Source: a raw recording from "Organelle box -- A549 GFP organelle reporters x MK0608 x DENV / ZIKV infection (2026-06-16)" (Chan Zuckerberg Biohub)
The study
Live human A549 lung adenocarcinoma cells carrying one GFP organelle marker and one mCherry virus reporter were filmed with or without dengue or Zika virus, and with MK-0608 (30 µM, blocks viral genome replication) or DMSO vehicle. The collection allows organelles and reporter to be compared across infection and drug.

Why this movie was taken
It is one field of the uninfected, DMSO control (well A1, 9 fields, which may overlap). Top left: GFP-SEC61B, an endoplasmic reticulum marker (maximum projection, perhaps not the whole cell depth). Top right: label-free phase, one plane. Bottom left: mCherry pAL40, a dengue infection sensor; from general knowledge, not the record, such sensors are anchored in the ER and enter the nucleus when cut by the viral protease. Bottom right: merge, GFP green, mCherry magenta. Spinning-disk confocal, 0.353 µm per pixel. Only 4 frames, at 0, 6, 12 and 18 h after the first; cells can move, divide or detach unseen between them. Fluorescence has gamma 0.7 and fixed contrast, and may saturate; bleaching, drift and focus are uncorrected.

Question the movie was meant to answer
Without virus or drug, how do the ER marker, the sensor and the cells look, and does anything change over 18 h?

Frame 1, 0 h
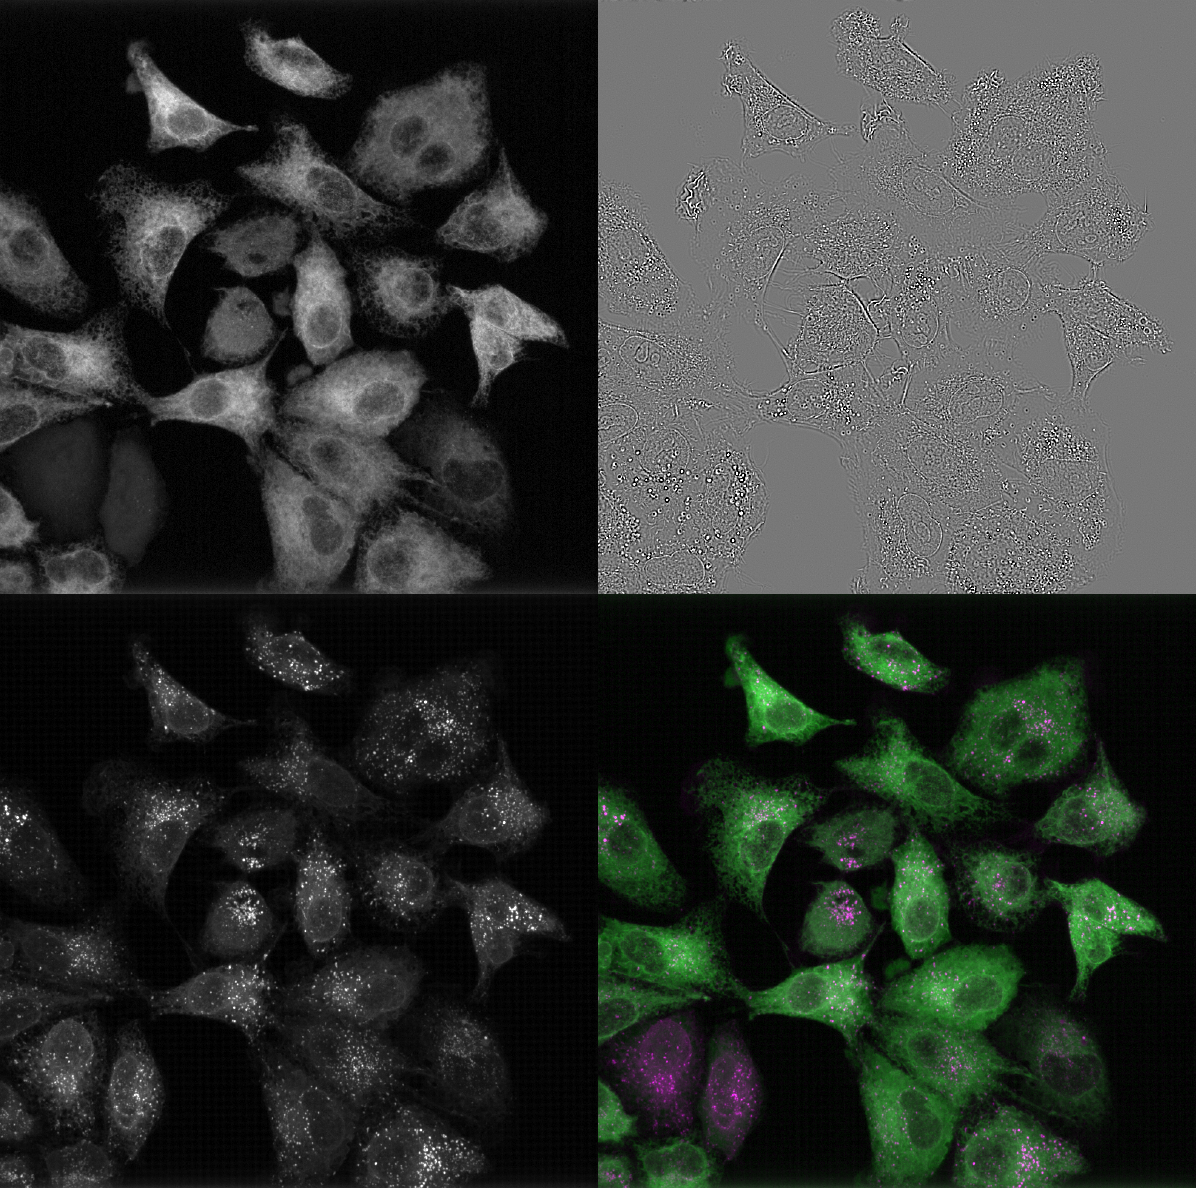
These A549 cells are adherent and spread, and they maintain a continuous ER. SEC61B, a subunit of the translocon that passes new proteins into the ER, marks the nuclear envelope, dense perinuclear ER and a lacy peripheral network of tubules, while nuclei stay dark. Dengue and Zika translate their polyprotein at this membrane and remodel it into replication sites, so this uninfected, DMSO-treated field sets the baseline for ER shape and for sensor location without viral protease.

The population looks healthy but varied. The sensor gives a faint ER-like haze and nuclear rim in many cells, consistent with membrane anchoring, plus bright puncta often gathered on one side of the nucleus. With no virus present, those puncta are not a sign of infection; they are probably lysosomes, where mCherry keeps fluorescing (PMC3931630), or sensor aggregates. A weak sensor haze already overlies many nuclei, usually dimmer than the perinuclear ER. It is most obvious in two neighbours that carry sensor but only a faint, non-reticular GFP signal with no nuclear shadow, so they may have little or no SEC61B reporter. Their mismatch suggests the two reporters are expressed independently.

One large cell is binucleate, and a few other nuclei are notched or lobed, a baseline variation that needs no virus. Two small, compact central cells have puncta clustered on their facing sides, and another small pair meets along a straight border; either could be daughters of a recent division. Bare substrate, about a third of the field, leaves room to move and divide.

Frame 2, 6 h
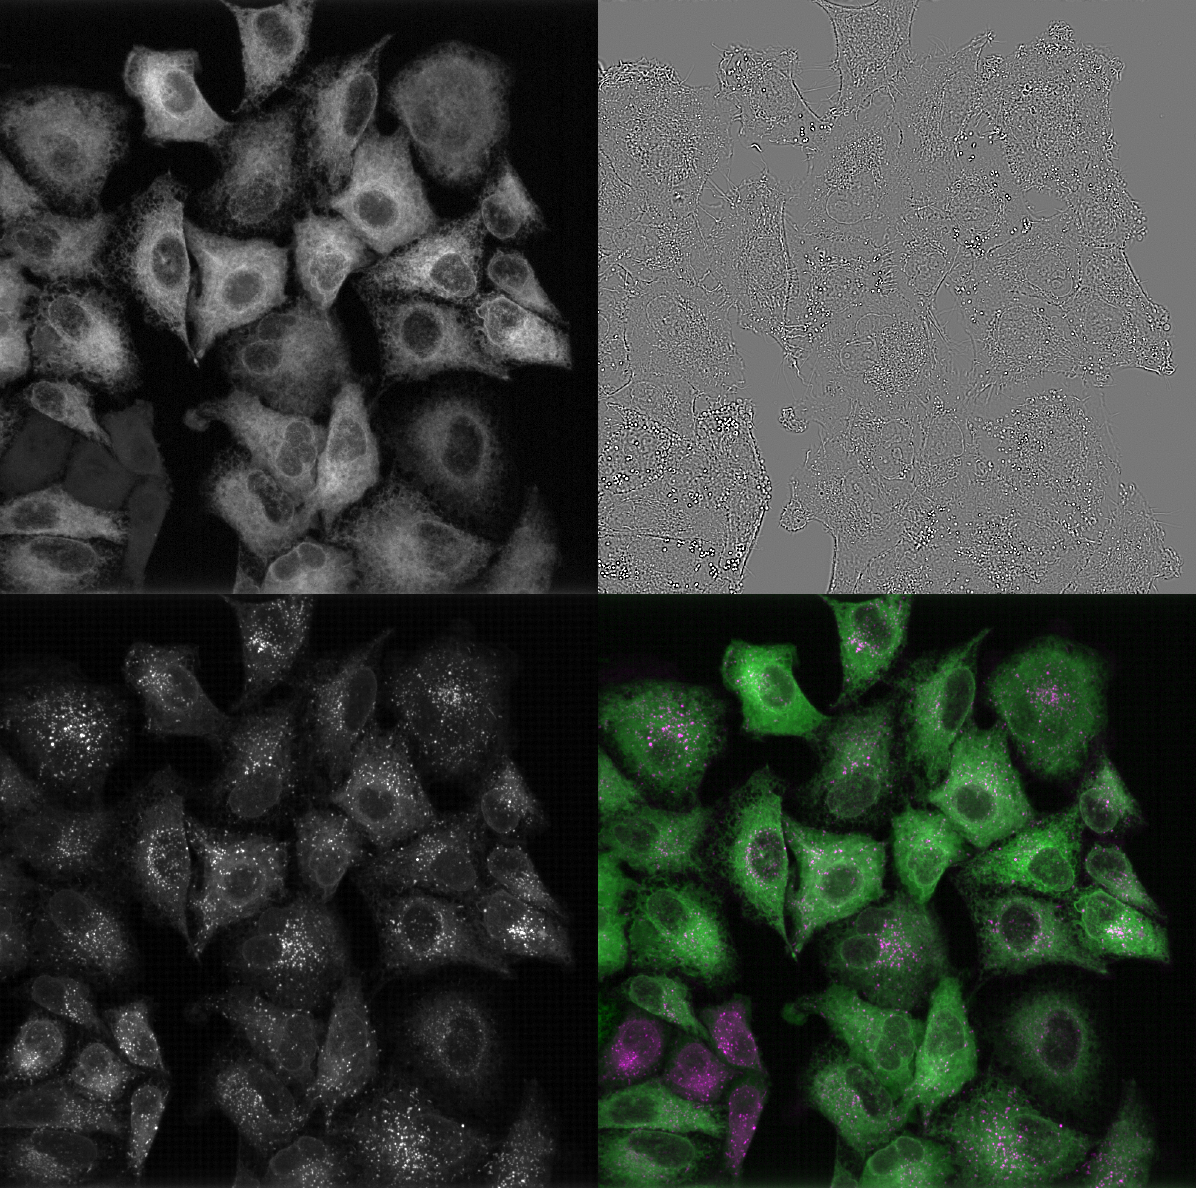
The culture is growing and moving as an uninfected population should. More cells now share the field, bare substrate has shrunk from about a third to under a fifth, and neighbours have rearranged so much that most cannot be traced across the 6 h gap, so division and crawling in from outside probably both contribute.

The best case for division is the pair that carried sensor but little SEC61B: four smaller cells with that same mismatch now sit in their place, in the same granule-rich patch seen in phase. Each covers less than two thirds of the area of the earlier cells. Probably each divided and passed its expression state to its daughters, though one of the four reaches the field edge and entry of related cells is possible.

SEC61B still marks continuous nuclear envelopes and lacy peripheral ER. Several envelopes are lobed, folded or wrinkled, one into three lobes, and two cells each appear to hold a close pair of nuclei. Such shapes are part of this line's virus-free variation and should not by themselves be read as infection.

The sensor remains in juxtanuclear puncta and faint rims. Weak haze still lies over many nuclei, below the perinuclear signal in most and strongest in the SEC61B-low cells; without viral protease, this probably reflects high expression, ER above and below the nucleus or a little released sensor, and sets a background for judging infection.

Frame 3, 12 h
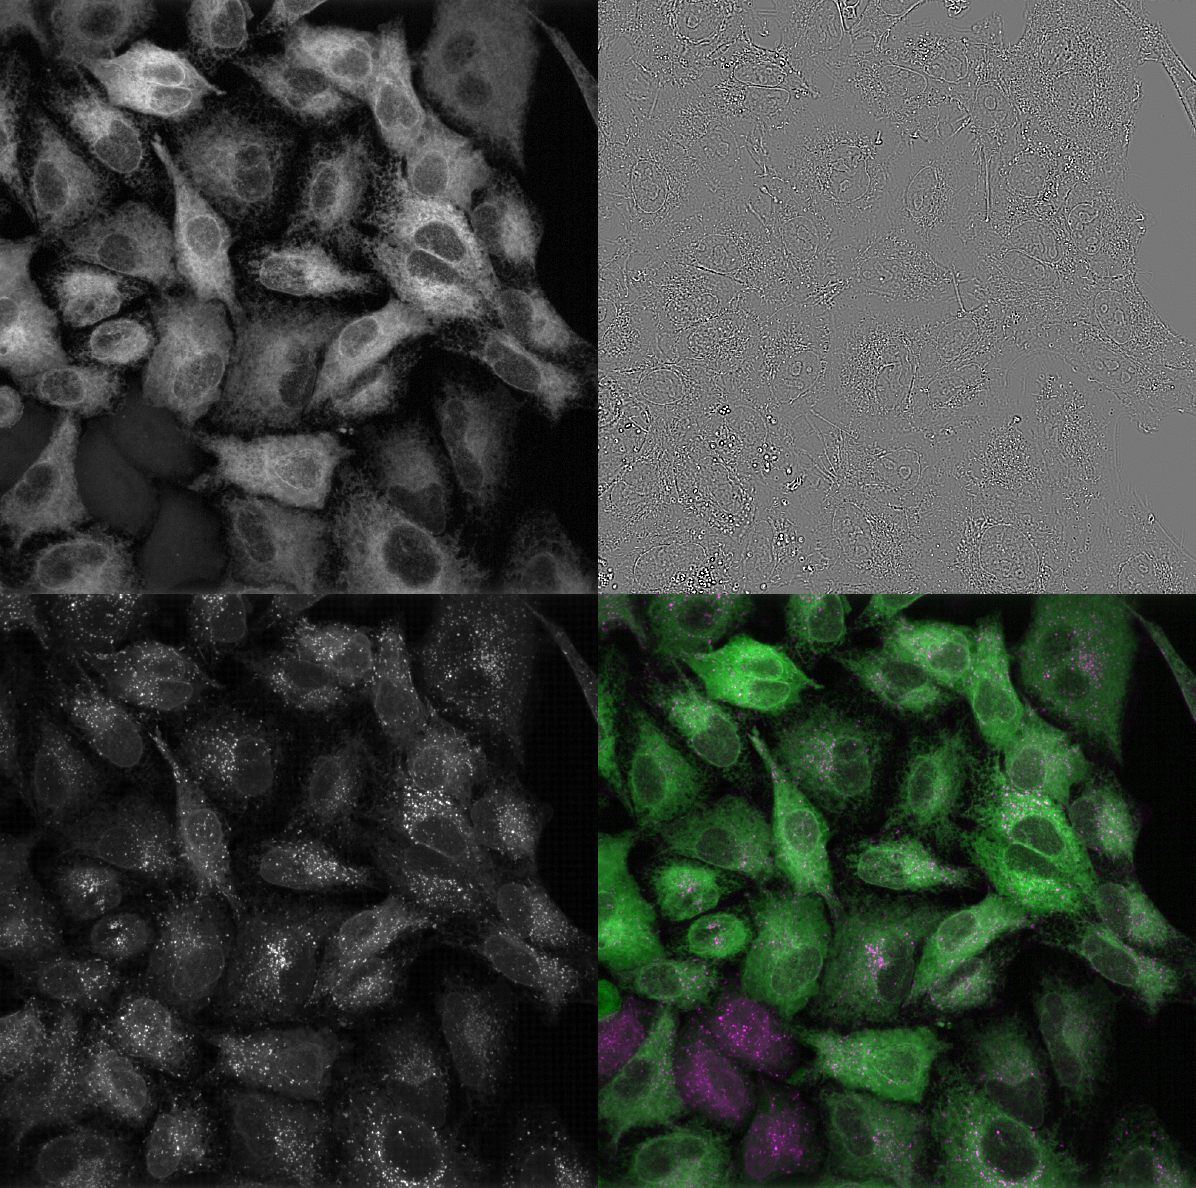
The population keeps filling its substrate: more cells are packed into the field, and bare substrate has fallen to roughly 6%, through some mix of division and migration. Two small, compact neighbours with tight puncta clusters may be recent daughters, although no mitosis was caught.

The SEC61B-low group still numbers about four, but its cells are broader, and a SEC61B-rich cell now lies among them. Respreading after division would explain this and modestly supports the earlier reading; the persistent mismatch points to a stable difference in expression.

Two SEC61B-bright areas each hold a closely apposed pair of nuclei, their centres about 9 µm apart. In one, sensor puncta lie on opposite outer sides, so these could be two abutting daughters or one binucleate cell.

SEC61B still outlines continuous envelopes and lacy peripheral tubules, without obvious collapse. Not all envelopes are smooth: several nuclei are notched or bilobed, as at earlier times. The sensor stays in juxtanuclear puncta and faint rims. The weak haze over many nuclei, including those of SEC61B-positive cells, is no stronger overall than before; it falls short of clear nuclear accumulation and reinforces the virus-free background.

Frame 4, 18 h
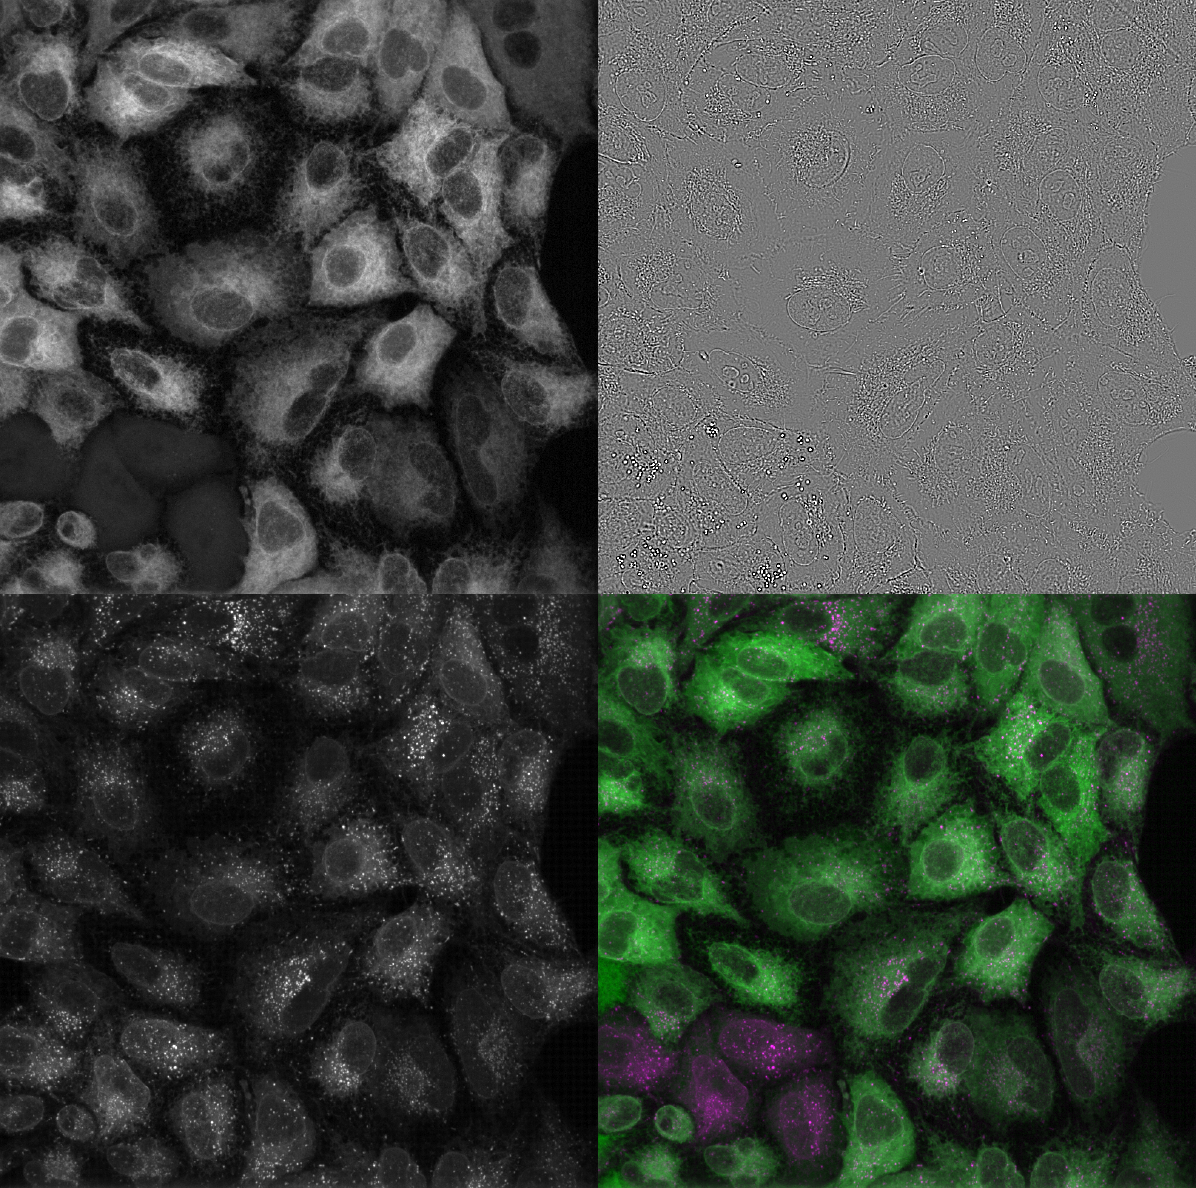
The population is still tightening into a near-continuous sheet; the remaining bare substrate, about 3% of the field, is mostly at one edge. Not every SEC61B-dark gap is empty: phase shows cell margins beyond the marker around some central cells, probably thin lamellae with sparse ER.

The two SEC61B-bright pairs, probably those seen 6 h ago, now read better as abutting cells than binucleate ones. In one, the nuclei have moved from about 9 to about 15 µm apart and each has its own puncta cluster, bright and coarse in one cell and finer in the other. In the other pair the nuclei are still pressed together, but the cytoplasm now extends in different directions and most puncta lie in one of the two cells. Sister cells separating after division would fit, but no division was seen. By contrast, the large binucleate cell at the upper margin, probably the one seen earlier, still holds two nuclei.

Four SEC61B-low cells remain as a compact patch, no longer split by a SEC61B-rich neighbour, so expression states persist while cells rearrange. Two small, rounded SEC61B-positive cells now lie beside this patch, possibly new daughters or poorly spread cells.

SEC61B still marks nuclear rims and peripheral ER, and the sensor stays in puncta, faint rims and weak haze without clear nuclear accumulation. Over 18 h this control changes in crowding and cell arrangement, with no obvious ER remodelling or sensor activation.

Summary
These A549 cells maintain a continuous ER while spreading, moving and probably proliferating. SEC61B, part of the channel that feeds new proteins into the ER, marks nuclear envelopes, dense perinuclear membrane and lacy peripheral ER throughout. The sensor gives a faint ER-like haze, nuclear rims and many juxtanuclear puncta.

At 0 h the cells leave about a third of the field bare. By 6 h more cells share it, under a fifth is bare and most neighbours have rearranged. Two SEC61B-low cells have been replaced by four smaller ones with the same mismatch, probably daughters, though immigration is possible. By 12 h these are broader and a SEC61B-rich cell lies among them; by 18 h they form a compact patch. The whole population has then become a near-continuous sheet, with only about 3% bare substrate, mainly at one edge. Division and migration probably both filled the space, but no mitosis was caught. Crowding and arrangement changed, while the ER's basic organization did not.

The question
The movie answers the question partly. All four frames show continuous nuclear rims and reticular ER, with no obvious collapse or virus-like remodelling. Some nuclei are lobed or notched throughout, so nuclear shape alone is not a sign of infection here. The sensor stays mainly in puncta, rims and haze; the number of puncta per cell-covered area and their typical brightness hardly change. Weak haze over many nuclei is present in every frame, strongest in SEC61B-low cells, and sets the virus-free background. It remains far from activation: in a dengue-infected, vehicle-treated field of the same experiment, sensor begins to fill some nuclei by 6 h and fills most by 12 to 18 h, while SEC61B gathers into dense masses beside many nuclei. A similar ER-anchored reporter likewise moved to the nucleus in infected but not uninfected U2OS cells (PMC9640912). Comparing 0 with 18 h shows the main change, increased crowding.

This is one field with a 6 h interval, so brief events and most lineages are lost. Fixed contrast and uncorrected bleaching and focus prevent a firm claim about expression levels. On its own this control cannot show sensor responsiveness or drug effects.

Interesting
1. SEC61B-low cells persist as a local patch (0–18 h), in a region rich in refractile granules shared with some neighbours. Their residual GFP-channel signal shows no ER network, so it may be autofluorescence. This could be a clone that lost or silenced the GFP reporter; any link to the granules is a guess. Persistence is clear, clonality moderately likely. Frequent imaging with nuclear tracking, endogenous SEC61B staining and a lipid-droplet dye would test this.

2. Sensor puncta often gather on one side of the nucleus, in virus-free cells. They could be lysosomes holding mCherry, which stays fluorescent there (PMC3931630), aggregates or, in part, autofluorescence. The pattern is clear, its identity uncertain. LAMP1 and centrosome co-labelling, plus reporter-free cells, would separate these.

3. A large cell holds two nuclei at 0, 12 and 18 h, probably the same cell, though a 6 h candidate does not clearly show both. Failed cytokinesis or fusion could explain it. Binucleation is likely, its origin unknown. Membrane labelling, DNA content and continuous imaging would distinguish them.

